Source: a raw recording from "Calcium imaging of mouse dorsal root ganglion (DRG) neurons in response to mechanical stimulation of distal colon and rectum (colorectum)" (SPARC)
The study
The authors record T12 to S1 ganglia kept connected to the mouse colorectum ex vivo, apply mechanical and chemical stimuli to the colorectum, and ask which sensory neurons respond and where they lie.

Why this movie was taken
It is one of many recordings, not chosen for what it shows, and may be uneventful. It films an S1 ganglion of mouse 20200827 (zymosan group; treatment not detailed). The stimulus, read from the file name, is probably graded colorectal distension (15 to 60 mmHg); onset times are not recorded. VGLUT2 sensory neurons express GCaMP6f (brighter when calcium rises); only a small share of them serve the colon. Left: widefield fluorescence, reduced in size. Right: the same field, aligned, showing each spot's rise over baseline relative to its surroundings (black none, white 7%), lightly smoothed, one contrast throughout. It hides field-wide changes; focus shifts, movement or debris can light it up, and rings or crescents when tissue shifts are probably dust. 175 frames, one kept in 7 of 1225, so brief events can be missed. No time stamps (complete recordings in the series last about 30 to 35 s) or scale.

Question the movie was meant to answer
Do any neurons in this ganglion change their calcium signal during the recording, and if so which, when and for how long?

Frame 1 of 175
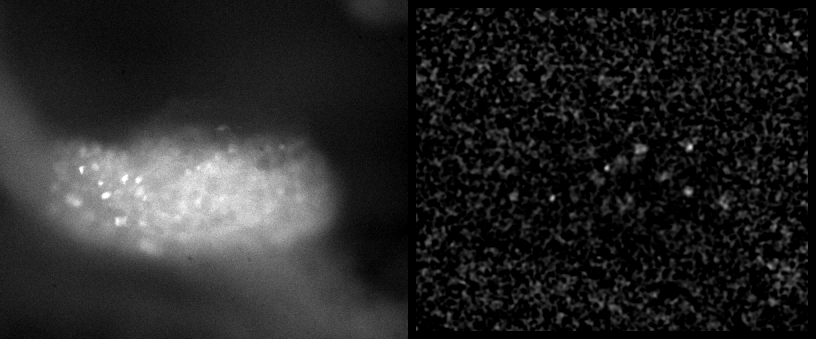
The S1 ganglion holds the cell bodies of sensory neurons, each with one axon that splits toward the periphery and the spinal cord. Sacral ganglia supply the colorectum partly through the pelvic nerve, but most somata here probably serve skin, muscle or other pelvic organs; in one mouse survey only 8% of colorectal afferents lay in S1 (PMC6513768). When the gut wall stretches, mechanosensitive endings depolarise and fire; spikes that invade the soma open voltage-gated calcium channels, and GCaMP6f brightens in VGLUT2 neurons. In such somata one spike adds about 3% or more, and the signal takes 1 to 2 s to return to baseline (PMC6513768). Graded distension, if that is the stimulus, would ask which somata are recruited and whether they fire briefly or throughout; in the same preparation each pressure was held for 5 s. Zymosan, an inflammatory agent, can sensitise such afferents in other work.

At the start the ganglion is mostly quiet. Packed somata glow dimly, and a cluster near one end is much brighter, which reflects stronger expression, high resting calcium or unhealthy cells, not necessarily firing. In the rise map a few compact, soma-sized or smaller spots within the ganglion stand slightly above the noise. These may be neurons with calcium modestly above their baseline, perhaps from ongoing activity, but a slight focus offset or bleaching could give the same picture; one frame cannot show whether any of them is changing.

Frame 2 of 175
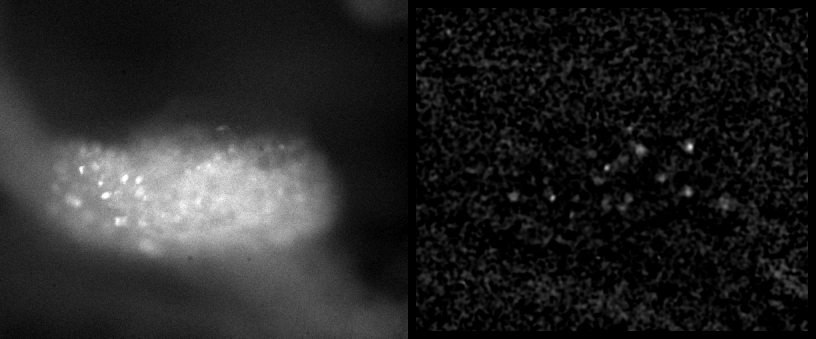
No neuron clearly starts or stops responding over this short step, probably about 0.2 s if the recording has the usual length. The same few compact spots stay raised in the same places while the surrounding speckle fades and shifts, so they belong to fixed structures and are not random noise. Several line up with distinct bright somata, including one or two in the bright cluster, which fits individual neurons sitting slightly above their baseline calcium.

The spot near the ganglion's upper edge, away from that cluster, looks a little stronger, but the difference is within what neighbouring frames could produce. A single spike in these somata leaves GCaMP6f raised for 1 to 2 s (PMC6513768), so persistence across one step could reflect ongoing firing, the tail of earlier spikes, or a small focus or bleaching offset. A neuron's calcium should rise or fall on its own schedule, whereas drift or bleaching would tend to change many spots together.

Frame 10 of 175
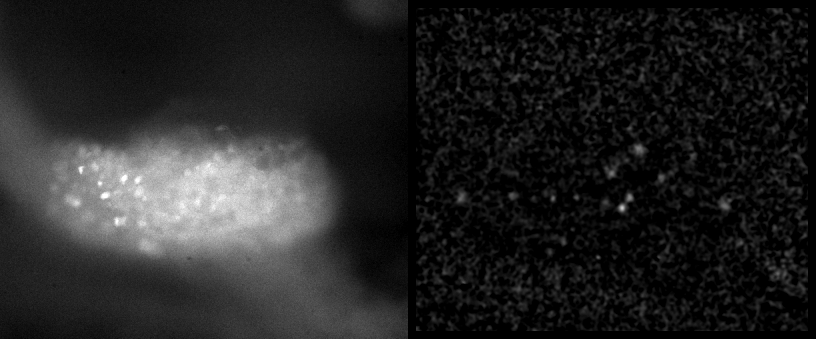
Individual neurons now change calcium on separate schedules, the pattern expected of cell-by-cell activity. Three somata that were up at the start fade together: the strongest, near the upper edge away from the bright cluster, one deeper in the ganglion below it, and a small upper-middle one. Over roughly 1.5 s they fall to between a quarter and a half of their rise. That smooth decline probably reflects calcium being pumped out and buffered after spikes fired before or around the start, although a settling of focus or illumination could also lower them together. Meanwhile two adjacent mid-ganglion spots brighten over several frames and stay raised, suggesting that one or two neurons are firing. The broad spot at the upper edge holds nearly steady.

Opposite changes argue against uniform bleaching or drift, although a slight tilt could still move some somata into focus and others out. A faint spot at the bright-cluster end is new and too brief to judge.

The ganglion also shifts minutely near the end, at about frame 8. A pressure step in the attached colorectum could do this, and companion recordings shift at the same moment. The mid-ganglion pair began to rise before it, so that step cannot have started them.

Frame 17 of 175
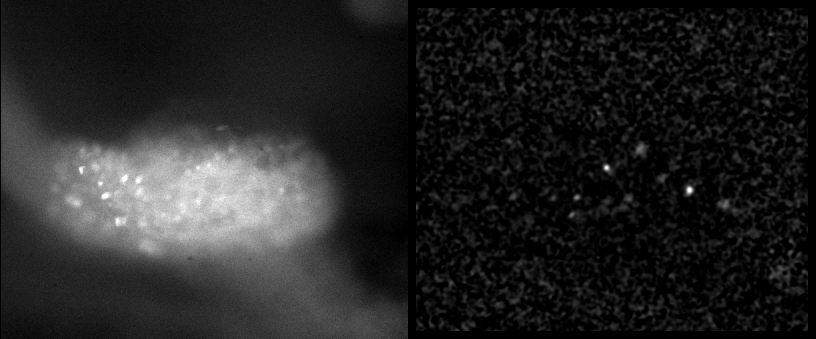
Two neurons far apart in the ganglion switch on within a fraction of a second of each other, giving the clearest activity so far. Both were fading a moment ago: the soma below the upper edge, near the end opposite the bright cluster, and the small upper-middle one. The first begins to rise about 0.2 s ahead, both climb for about a second, and both stay bright, visible as small somata in the raw fluorescence. Rises of roughly 5 to 8% built over this time fit several spikes admitting calcium faster than it is cleared. A shared input such as gut stretch could recruit both, since they start up to about a second after the ganglion's small shift, but so could coincidence.

Of the mid-ganglion pair, one dims to about a third while the other stays clearly raised, so they are separate cells with separate discharge. A soma between this pair and the bright cluster peaks and begins to fall, and one at the cluster end completes a bout of about a second. The broad, dim spots near the upper edge and far end barely change; they more likely reflect a steady offset than spiking. That stability also makes a focus shift an unlikely cause of the two sharp rises.

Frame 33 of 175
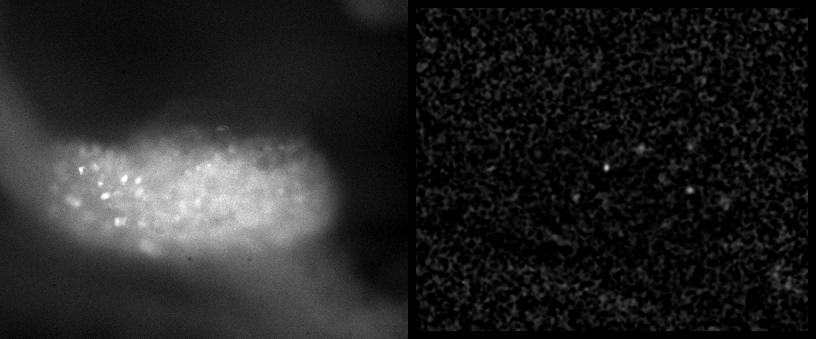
The two active neurons keep firing in separate bouts, so calcium in each falls and rises again over about three seconds if the recording has the usual length. The upper-middle neuron dims first, then recovers while the far-end neuron is still declining to its low point. The far-end neuron then climbs to a second peak as its partner dips, and at the end it is falling again while the upper-middle one is up. Each fall probably reflects calcium clearance as firing slows, and each return a fresh group of spikes.

This alternation weakens the earlier idea of one shared input: a common stretch could raise both cells' excitability, but their spike timing looks independent. Irregular ongoing discharge fits equally well.

The broad spots near the upper edge and far end only fade slowly, consistent with a drifting offset. The soma at the upper edge, above the far-end neuron, which was the strongest at the very start and then went dark, flickers weakly and is rising again at the end. Its return in exactly the same place makes it more likely a neuron firing intermittently than noise.

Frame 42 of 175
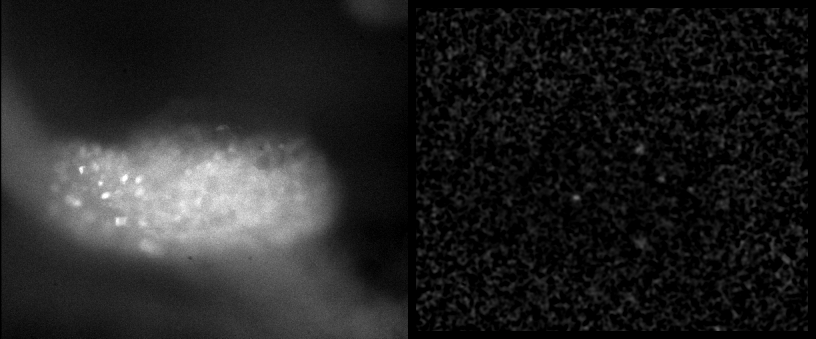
The two neurons that had been alternating now both fall quiet, with calcium cleared faster than new spikes admit it. The far-end neuron finishes its decline first. The upper-middle one stays high for roughly another 0.7 s, then drops close to background within about a second.

Other cells take over weakly. A soma deeper in the ganglion, on the bright-cluster side of the upper-middle neuron, flickers and then stays raised to the end. The small upper-edge spot dims, returns in exactly the same place and fades again, which favours a soma giving brief calcium transients over noise.

The broad far-end spot swells by about 1% and falls back while the broad upper-edge one holds. It may be a neuron below focus, its signal spread by scatter, but the change is too small to separate from its slow fade.

In the last two frames a soma at the ganglion's lower edge begins to brighten, just after the ganglion shifts slightly at about frame 40. Companion recordings shift then too, so a pressure step in the colorectum is a likely cause of the movement and a possible cause of the rise. The rest of the turnover is staggered, more like irregular, cell-by-cell discharge than sustained recruitment.

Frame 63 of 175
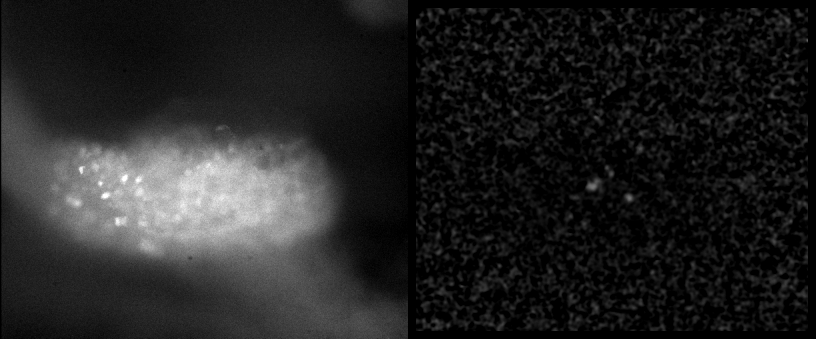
One mid-ganglion neuron now carries the longest activity of the interval. It is one of the pair that was raised at the start. It switches on within about 0.6 s, soon after the ganglion's small shift, and stays raised for the whole remaining 4 s, sagging midway, recovering, then dimming at the end. A single spike's signal would be gone in 1 to 2 s, so this neuron is probably being topped up by repeated firing. The timing would suit a 5 s pressure step. The lower-edge soma that rose at the shift is dark again within about a second, and the soma deeper on the bright-cluster side drops out over about 2 s.

Between these and the upper edge, close neighbours light in turn. A spot touching the upper-middle neuron flickers first, then that same upper-middle neuron fires two short bouts, its neighbour follows, and finally a broader soma nearer the bright cluster brightens, first weakly and then more. They overlap in time and keep fixed positions, which argues against drifting debris. Coupling between neurons, found in a minority of cells in inflamed ganglia (PMC4602093), could produce this sequence; so could chance or a common stretch.

The upper-edge soma gives another transient, and one at the bright-cluster end gives two bouts of about a second. The broad upper-edge spot slowly fades, still consistent with an offset.

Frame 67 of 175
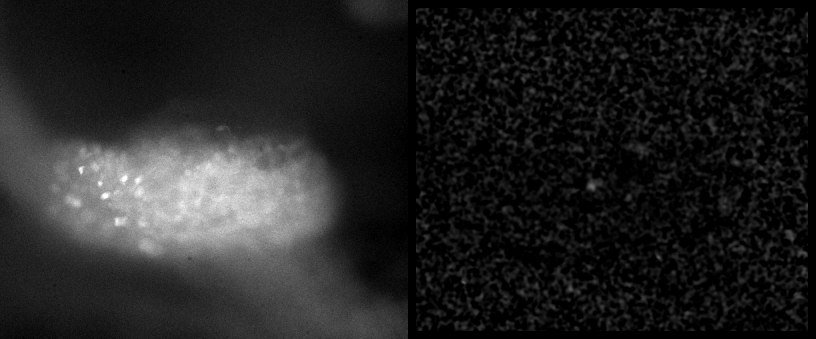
The active group is winding down, with one neuron still gaining calcium as its neighbours lose it. The mid-ganglion neuron that had the longest bout keeps declining, losing nearly half its remaining rise over about 0.8 s. That gradual fall is the speed expected when spiking stops and calcium is cleared over 1 to 2 s. The upper-middle neuron and the spot touching it also sink into the noise.

The broader cell that lit last climbs for another 0.4 s to a peak of about 5%, then begins to weaken. A single burst with slow clearance, or a few added spikes, would both fit. Its signal now centres on a compact core, so my reading of it as a broad cell is less secure. Because these neighbours did not fall together, a focus shift is unlikely; any coupling between them did not synchronise their ends.

The tissue's slight displacement also relaxes at about frame 65, as it would if a pressure step ended, so the long bout's decline could mark the end of a stretch. The broad upper-edge spot remains faint. A late spot beyond the ganglion's edge is not a soma.

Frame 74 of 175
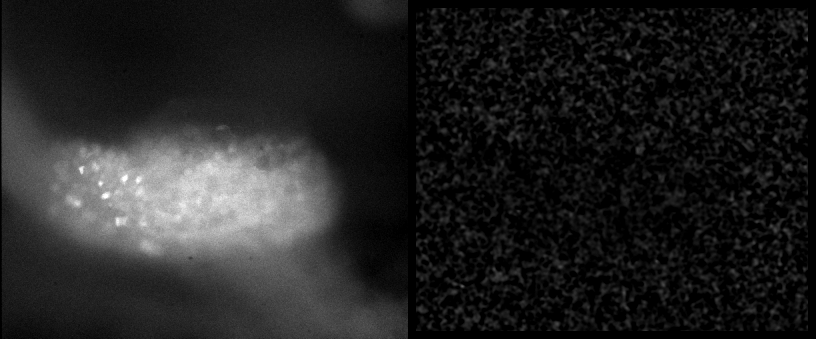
The ganglion settles into its quietest state so far, with the last active neuron clearing its calcium. The cell that had outlasted its neighbours fades smoothly to background within about 0.8 s, with no second rise until the last frame or so, as expected if spiking has stopped and pumps and buffers are lowering calcium. The mid-ganglion neuron's remnant also dwindles. The diffuse far-end patch goes too, so it was not a returning neuron.

As that cell fades, a spot deeper and toward the bright cluster rises, peaks and falls within roughly 0.8 s. It is in the place of the soma that fired several times earlier, so one or a few spikes in that neuron are the likeliest source, despite its low amplitude.

The faint broad upper-edge spot persists weakly in place, perhaps an offset or low-level firing. This lull coincides with the gap in which the ganglion sits back at its resting position, so a pause between pressure steps could explain it; intermittent discharge that happens to lapse fits as well. At the very end the tissue starts to shift again.

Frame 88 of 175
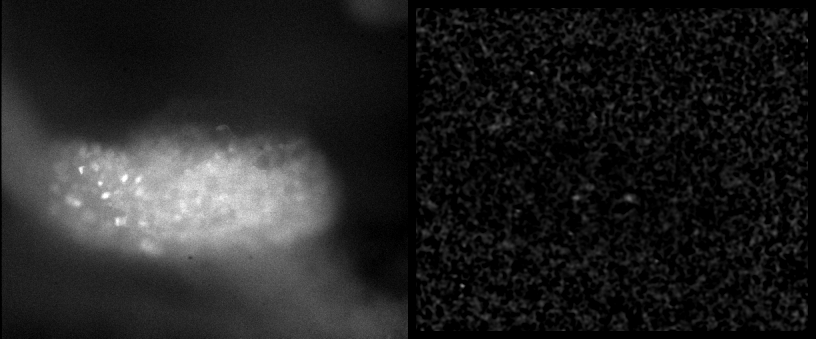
The quiet spell was only a lull: several neurons fire brief bouts over roughly 2.5 s, most beginning within a second or so of the ganglion's new shift at about frame 73. The soma at the lower edge brightens first, peaks within about 0.8 s and is near background after about 1.5 s, although the tissue stays displaced. That fits a short burst followed by clearance better than movement. It also rose for a moment just after the previous shift, so it may be an afferent that signals the onset of a stretch.

The mid-ganglion neuron of the earlier long bout rises soon afterwards and weakens. Then the far-end neuron that alternated near the start peaks and fades over about a second, with the upper-edge soma giving a small transient above it. The soma toward the bright cluster flickers early, sags, returns and peaks late, so it probably fires in two bouts. At the end the mid-ganglion neuron is raised again, but faint crescents beside it suggest tissue movement, so that last rise is less secure.

A mechanical stimulus could have triggered the start of this cluster. The different onsets and lack of shared, lasting recruitment still leave room for irregular discharge.

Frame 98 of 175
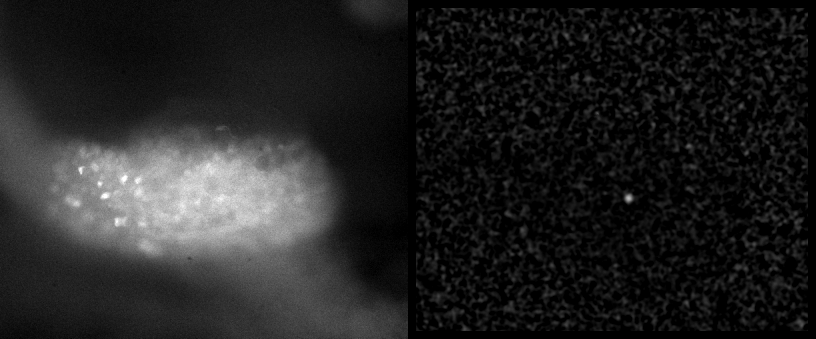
One mid-ganglion neuron keeps firing while others join only briefly. It is the cell that had the long bout earlier and whose latest rise I called insecure because of nearby crescents. It now stays up for the whole interval of about 2 s, sagging midway and then climbing to a compact, round peak with no crescent, so tissue shift is a poor explanation. A lone spike's signal would only decline over this time, so the second climb needs fresh spikes. Its neighbour toward the bright cluster drops out early.

The far-end neuron switches on again within about 0.4 s and fades over roughly the next second, as a short burst would. As it fades, two adjacent spots at the bright-cluster end rise nearly together and largely vanish within about a second. Coupling or shared input could link them, but beside such bright, high-contrast somata a small movement is also possible.

All this happens while the ganglion remains slightly displaced, probably during a held pressure step, and the displacement relaxes only in the last frame or two. One neuron outlasts the turnover, so a sustained response of a single cell to that stretch is possible, but a population response is not evident.

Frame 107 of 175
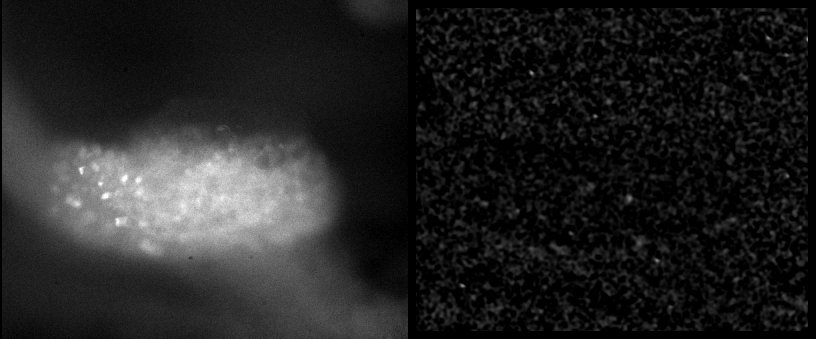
The mid-ganglion neuron ends its long bout and clears its calcium, just after the ganglion relaxes to its resting position. It holds its compact peak briefly, then loses about 60% of its rise over roughly 0.8 s, if the recording has the usual length, leaving a weak remnant. That decay fits spiking that has slowed or stopped while pumps and buffers catch up. The upper-edge soma gives one more weak transient; otherwise the ganglion is again nearly silent.

In the last two or three frames the tissue jumps abruptly, more than before. A diffuse band lights along the lower part of the ganglion and sharp specks appear well outside it. The same specks light at the same time in other recordings of the series, as dust fixed on the optics would when the tissue moves past it. Stepped distension tugging on the attached nerve is therefore the likeliest cause, although pressure was not recorded. The mid-ganglion neuron's signal partly returns, the lower-edge soma rises at once, as it did after the two previous shifts, and a faint patch appears just toward the bright cluster from the mid-ganglion neuron. None can be counted as firing until it outlives or departs from the movement.

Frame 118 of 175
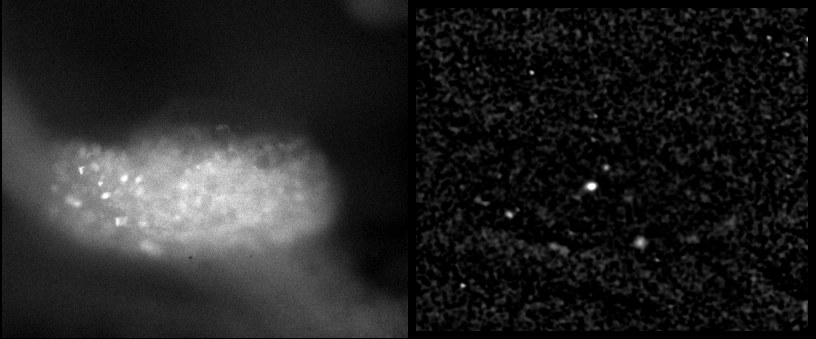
One neuron is now recruited strongly, probably by repeated spikes that admit calcium faster than it can be cleared. It lies in the mid-ganglion, just toward the bright cluster from the cell that had the last long bout, in the same place as the broader soma that fired briefly much earlier. It climbs steadily through the whole interval of about 2.2 s and is still rising at the end, as a compact soma. The tissue by contrast jumped within two or three frames and then held, so displacement poorly explains this slow, isolated rise. A neuron driven by the held stretch would behave this way, but one cell cannot establish that.

Others differ in timing. The older mid-ganglion cell stays moderately raised for most of the interval, then fades. The upper-edge soma peaks and fades within about a second and is returning at the end. The upper-middle neuron, which was active near the start, switches on in the last half second.

The lower-edge soma comes and goes in three pulses of growing height, and a spot in the bright cluster in two. Repeated short discharges could do this, but the diffuse band and outside specks show that the ganglion is still displaced, so these two remain less certain.

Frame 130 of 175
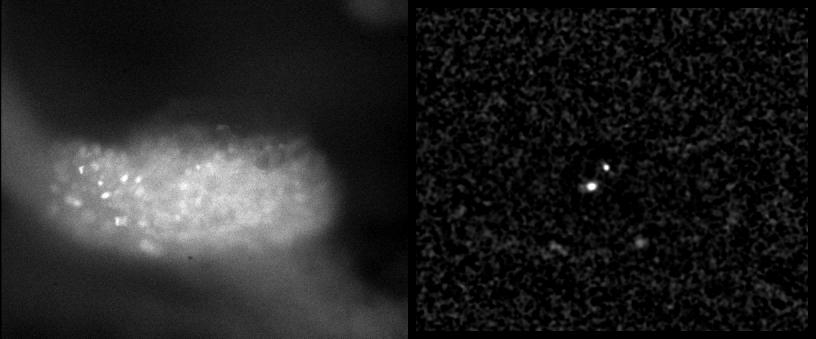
Two neighbouring mid-ganglion neurons now fire together, and they stay active after the ganglion settles back. The strong neuron remains raised throughout, bringing its bout to nearly 5 s if the recording has the usual length. Its signal reaches the map's ceiling, but in the raw fluorescence its rise of about 13% sags by roughly a third near the end and turns up again, so firing slackened and then resumed. The upper-middle neuron beside it dips, builds over roughly a second and then holds, as a neuron gathering spikes would. The older mid-ganglion cell fades out altogether.

At the end the specks outside the ganglion vanish and the diffuse band fades, as they would if the pressure were released, yet both neurons persist, so displacement does not explain them. The round lower-edge soma dims while the specks remain and returns later, making it more likely a neuron firing in separate bouts. The upper-edge soma nearer the far end stays up for about 2 s with several small peaks and falls as the specks go; its transients at quieter times make firing plausible.

The staggered onsets could reflect different distension thresholds, coupling or chance.

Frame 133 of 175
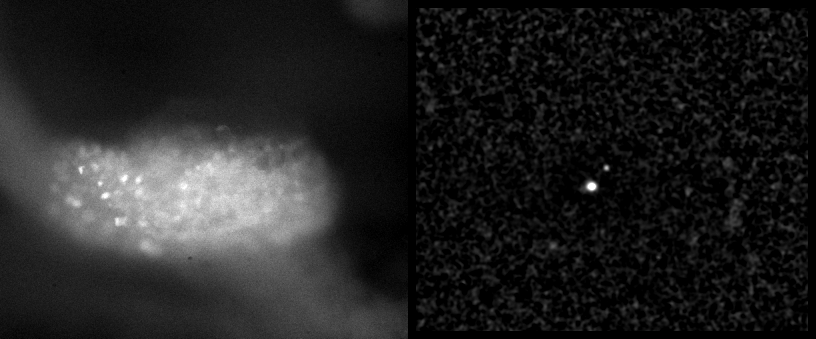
The two mid-ganglion neurons separate: the strong one gains calcium again while its upper-middle neighbour begins clearing. In the raw fluorescence the strong neuron rebuilds from its sag to its highest level, about 14% above baseline, within roughly 0.4 s; the map shows only its ceiling. New spikes are needed for that, and they come just after the ganglion has relaxed, so it is either still discharging after a stretch or responding to the release. Its neighbour dims step by step but remains above background, as expected if its firing has slowed and pumps are catching up. Whatever started them close together, through shared input, coupling or chance, does not hold them at the same level.

The round lower-edge soma loses most of its rise over about 0.6 s, which fits the end of a short bout. A brief crescent at the upper edge suggests slight movement then, so that fade is less secure. The far-end neuron begins a weak rise. A diffuse patch at the ganglion's far margin is too broad and faint to count as a neuron.

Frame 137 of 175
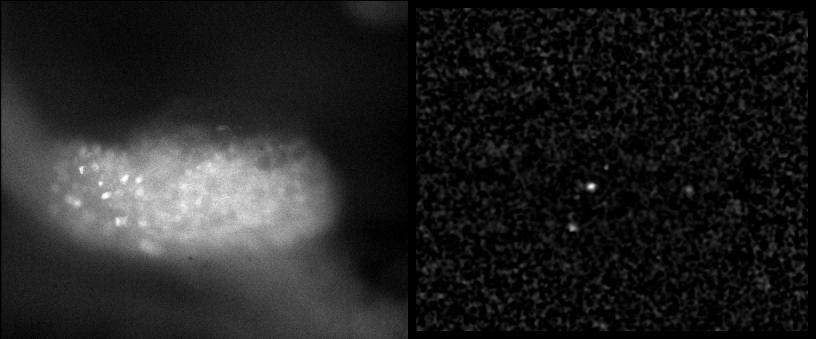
The strong mid-ganglion neuron starts to clear its calcium, over about 0.8 s if the recording has the usual length. In the raw fluorescence its rise falls steadily by about half, beginning before its spot leaves the map's ceiling. A fall this smooth fits firing that has stopped or nearly so, with pumps emptying a heavily loaded soma. Its upper-middle neighbour continues down to a faint remnant, so both bouts are ending soon after the ganglion relaxed. Both declines are what the end of a stretch would give, though neither proves it.

Meanwhile the far-end neuron completes a rise of about 0.8 s and is already fading, as a brief burst would. A compact spot between the strong neuron and the lower edge appears only in the last two frames; it is separate from the lower-edge soma and may be another neuron starting to fire. Both rise with the tissue at rest, so gut stretch is not needed for firing here, unless they respond to its release. Opposite changes argue against a focus shift, and activity again passes between cells without population-wide recruitment.

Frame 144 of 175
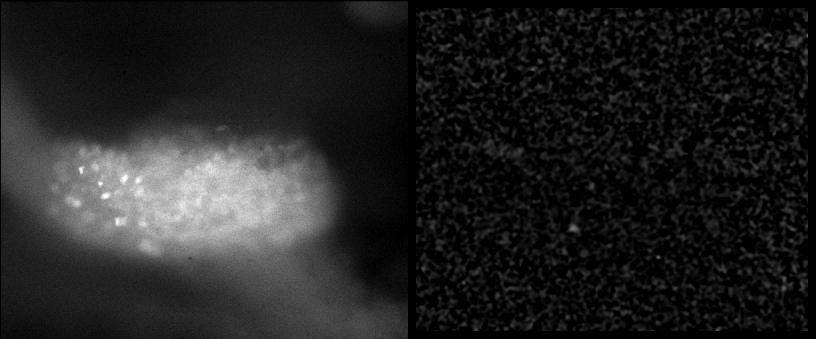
The strong mid-ganglion neuron nearly completes its calcium clearance, ending the longest continuous bout seen so far, about 7 s if the recording has the usual length. Its rise shrinks in small steps over about 1.4 s to a faint remnant, without a clear second peak. Such a slow tail can come from a few residual spikes, but a long train also loads the soma heavily. In other sensory neurons mitochondrial uptake and sodium-calcium exchange add to the recovery time after large loads (PMC6709205), so spiking may already have stopped.

The far-end soma is gone within about 0.4 to 0.8 s, as expected for a lighter load, and the neighbour toward the upper edge fades slowly into noise. The spot nearer the lower edge peaks early, at about 6%, and dims but stays raised in place, which supports a separate neuron firing briefly. Small crescents at the upper edge hint at slight movement, so its last shape is less reliable. No new neuron joins, and the ganglion is again nearly silent.

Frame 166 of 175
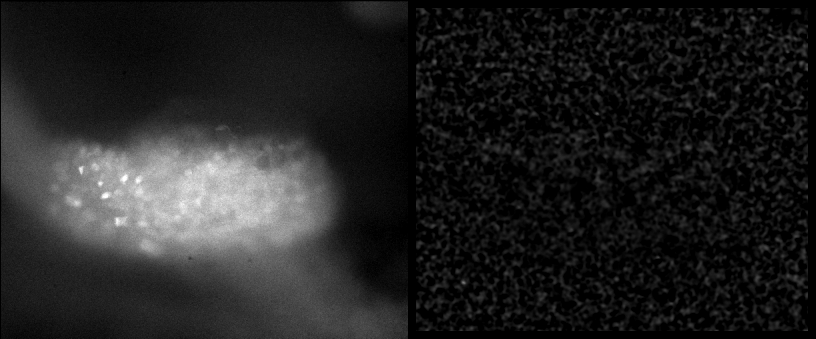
The ganglion enters its longest quiet period so far, roughly 4 s if the recording has the usual length, with most visible somata near baseline and the tissue at rest. The neuron nearer the lower edge loses about half its remaining rise within a second, recovers slightly, then sinks to a weak plateau of about 2% that outlasts the interval. A second, smaller group of spikes and slow clearance would fit. The strong mid-ganglion neuron's remnant is lost.

About midway, a dim, broad patch appears and is gone within about 0.8 s. It is centred roughly a soma's width from the strong neuron, so it is not a new bout of that cell and may come from one below focus. Soon afterwards the upper-middle neuron gives one small transient, rising about 3% within half a second and fading over the next second, the size and speed reported for a single spike or a few (PMC6513768). A faint streaky band across the upper ganglion at the end looks more like slight tissue movement than a soma.

No neuron sustains a response here. The quiet would fit the end of a pressure series, but a lapse in intermittent discharge cannot be excluded.

